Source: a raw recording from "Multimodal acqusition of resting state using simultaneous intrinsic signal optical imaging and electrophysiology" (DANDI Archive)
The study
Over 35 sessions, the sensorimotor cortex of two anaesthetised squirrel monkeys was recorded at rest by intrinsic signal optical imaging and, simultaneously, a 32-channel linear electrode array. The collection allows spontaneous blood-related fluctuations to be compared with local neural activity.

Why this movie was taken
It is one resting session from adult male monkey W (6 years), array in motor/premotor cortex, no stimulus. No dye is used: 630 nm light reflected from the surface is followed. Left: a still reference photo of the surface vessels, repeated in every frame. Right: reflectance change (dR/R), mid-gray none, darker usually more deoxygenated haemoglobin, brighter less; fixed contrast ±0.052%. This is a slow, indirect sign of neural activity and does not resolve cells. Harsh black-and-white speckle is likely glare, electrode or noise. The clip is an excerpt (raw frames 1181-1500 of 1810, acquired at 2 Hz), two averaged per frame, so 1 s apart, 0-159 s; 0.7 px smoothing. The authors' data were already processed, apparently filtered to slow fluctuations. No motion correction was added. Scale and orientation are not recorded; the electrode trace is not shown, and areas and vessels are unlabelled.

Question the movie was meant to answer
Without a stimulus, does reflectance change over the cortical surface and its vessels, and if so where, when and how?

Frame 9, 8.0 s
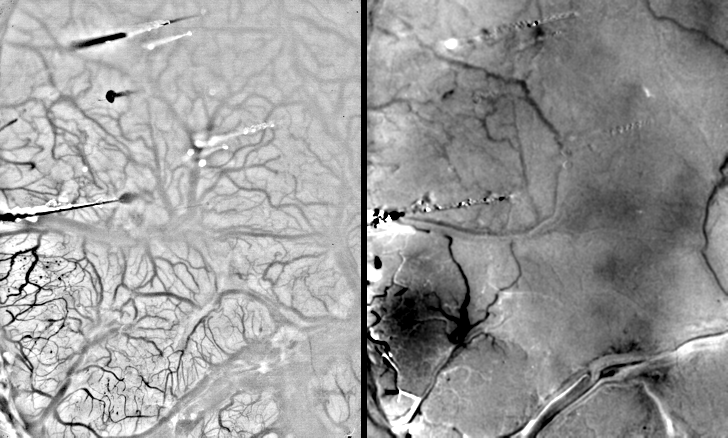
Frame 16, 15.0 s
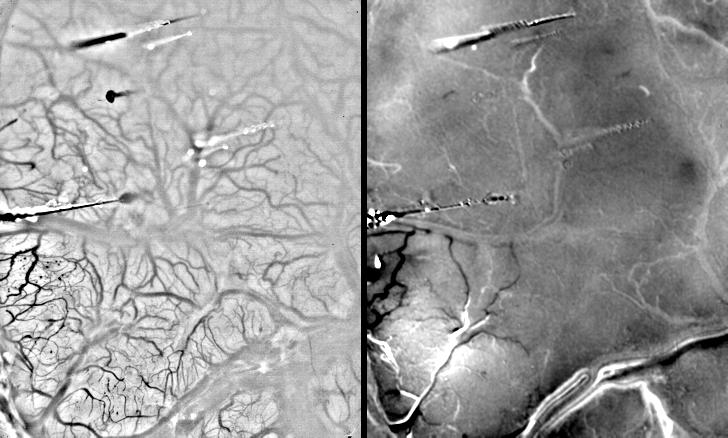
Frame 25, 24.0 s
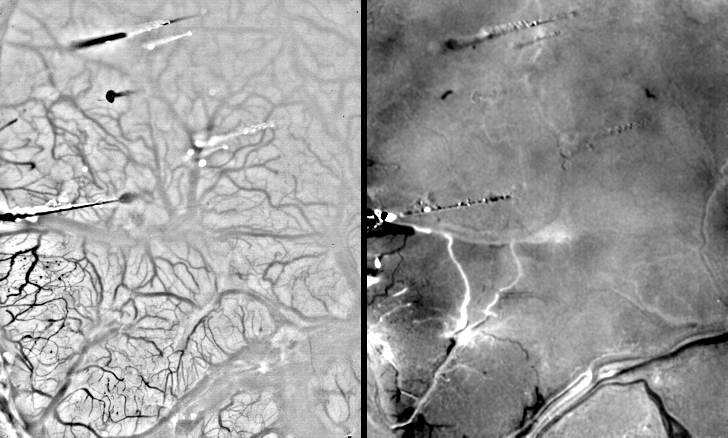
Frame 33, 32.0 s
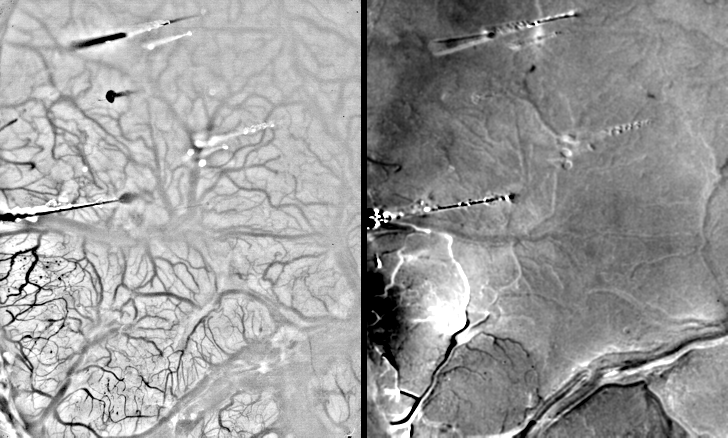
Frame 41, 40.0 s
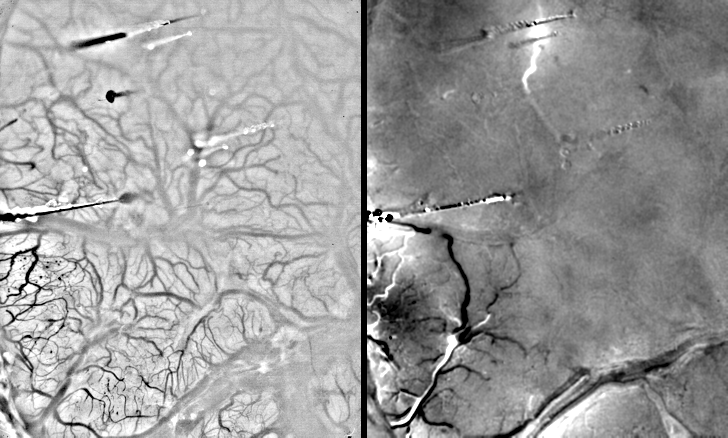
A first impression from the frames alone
The upper branch seems to track the patch's rate of change rather than its level, like an inflow valve filling a tissue store. Seen: the branch is dark while the patch brightens (about 8-13, 49-51, 79, 104-107, 118-122, 151-158 s). It is bright while the patch darkens or loses surplus (18-24, 58-66, 86-92, 95-100, 112-114, 125-131, 147-149 s). The notes called 58-62 and 87-92 s exceptions because both were bright, but at those times the patch surplus was shrinking, so a rate rule covers them. Known: a dilated artery puts more absorbing blood in its own light path and raises inflow, and tissue deoxyhaemoglobin then accumulates or washes out over seconds. Inference: branch calibre sets the rate at which the patch gains or loses oxygenation. Two windows do not fit: 29-34 s (branch bright, patch brightening) and 38-42 s (branch dark, patch darkening). Any pair of slow signals a quarter cycle apart would look the same, so this is a hypothesis from frame reading.

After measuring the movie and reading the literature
Brain vessel only weakly tracks neighbouring patch's rate
In one resting-monkey clip a surface vessel and a nearby cortical patch both brighten and darken strongly, but the vessel gives at most a weak hint of how fast the patch is changing, and no vessel in five other clips clearly repeats it.

The tests that would decide the mechanism could not be run: vessel type, diameter, flow and the unclipped full recording are unavailable. The test that could be run, the vessel against the patch's rate of change, came out against a rule.

A thin surface vessel beside a patch of resting squirrel-monkey cortex swings strongly over tens of seconds, as does the patch. The first reader proposed an inflow valve: dark while the patch brightens, bright while it darkens. The listed windows are read correctly: 13 of 13 have the predicted patch slope, 12 of 13 the predicted raw vessel sign. They cover 69 of 160 frames, 78% of which agree; in the other 91, 42% agree. Counted by whole vessel phases, 8 of 14 agree. The correlation with patch rate is -0.13 to -0.26, two-sided p=0.09 to 0.40, and the fastest brightening, at 75-80 s, happened with the vessel near neutral.

Some evidence goes the other way. When the vessel is strongly dark or bright (117 frames), 66% agree with the patch core, p=0.03 to 0.05 after correction over thresholds, and a control lobule and far tissue do not show it. The test was chosen late, fades for the whole patch (p=0.06 to 0.08), and in five other movies is not seen: none has a negative mean over its vessels, and 0 of 7 hand-picked vessel-tissue pairs from four of them pass. One vessel beside a patch in the same monkey has the opposite sign. Simulations show that a dominant slow store would have been found, a 30% contribution often not. I therefore keep about a one-in-eight chance of a minor contribution by this one vessel to this one patch.

Averaging two frames cannot create 13-53 s swings. The authors' unknown slow filter could make unrelated signals look a quarter cycle apart, and a 160 s excerpt holds few cycles. Display clipping (37% of core pixels) flattens the patch's rate; unclipped frames give r=-0.25 to -0.31, not significant two-sided. The best lag has the patch leading by 8-9 s, corrected p=0.053, which is the wrong order for a valve.

By inference, what remains is ordinary, partly independent vessel and tissue rhythms, as in exposed human cortex (PMC6099526) and rat surface arteries. The record contains no such analysis and no paper was found. Nothing new is established.

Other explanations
1) Inflow valve filling a store: leaky-store fit R2=0.03 raw (p=0.25), 0.07 contrast (p=0.10); branch near neutral at the fastest rise. For: 66% sign agreement at strong deflections, core-specific. As a dominant rule about 0.03; as a minor share about 0.12.
2) Lagged level relation: best lag has the PATCH leading the flank-subtracted branch by 8-9 s, r=0.50-0.59 over the patch ROIs; raw branch 0.33-0.42, not significant. Corrected over ROIs, traces and lags p=0.053. Wrong order for a valve, but half-cycle ambiguous and affected by flank subtraction. About 0.15, can coexist with the main explanation.
3) Independent oscillation of vessel segments: coherent over about 60 px of branch (r 0.95-1.0), falling to about 0.35 near the node; the trunk below is mostly opposite, down to -0.8, but it may be another vessel and the centreline sampling there alternates sign. Plausible contributor, 0.5.
4) Oxygen content or venous change instead of calibre: profile change peaks at the vessel centre with similar half-width, about 4 px read by eye and clipped, dark or bright. Undecided.
5) Processing or display artefact: see report; under 0.05 for the signals themselves, but the unknown filter can make quarter-cycle relations between slow signals look lawful.

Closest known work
Nearest: PMC6099526 (opened, passages): exposed human cortex, slow oscillations near 0.1 Hz in local, overlapping regions with their own frequencies and phase differences up to nearly a period; arteries 'do or just do not take part'. Same: neighbouring vessels and tissue with separate slow rhythms. Differs: human, hyperspectral, about 0.1 Hz, and the passages read state no vessel-vs-tissue-derivative law.
PMC12715225 (opened, passages): anaesthetised rat surface-artery vasomotion, one form travelling along arteries; tissue oxygen measured. Same: spontaneous slow vessel signals. Differs: identified arteries, blood-volume measure, no such law in the passages read.
PMC6756514 (opened, passages): human BOLD lag structure along the vascular tree; only generally related.
PMC3235153 (abstract opening only, not opened): vasomotion in cat thalamus.
Left as new: nothing established; only an untested weak sign association in one clip.

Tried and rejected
Three branch definitions and several tissue ROIs: no two-sided significant derivative r. Unsaturated frames: r=-0.25 and -0.31, p=0.18 and 0.10. Leaky integrator and branch-leading lags: no rescue. Pixel map of r with dPatch/dt: weak and broad, extremes -0.47 to +0.44, while maps for patch level (0.97) and branch (0.92) recover the known structures. Thirds of the clip: derivative r -0.09, -0.28, -0.04. Positive control: synthetic store always detected at 70% or more of patch variance with 8 or 20 s time constant, but 70% of runs at 3 s, and 33-67% at a 30% share, so a minor effect could be missed. My first reading that the control lobule does as well as the patch holds only for derivative r (-0.15); the strong-deflection sign test separates them, so I withdrew it. Automatic level correlations are biased by surround subtraction and not used. Could not be run: full 1810 frames, unclipped dR/R, electrode traces, vessel diameter or flow.

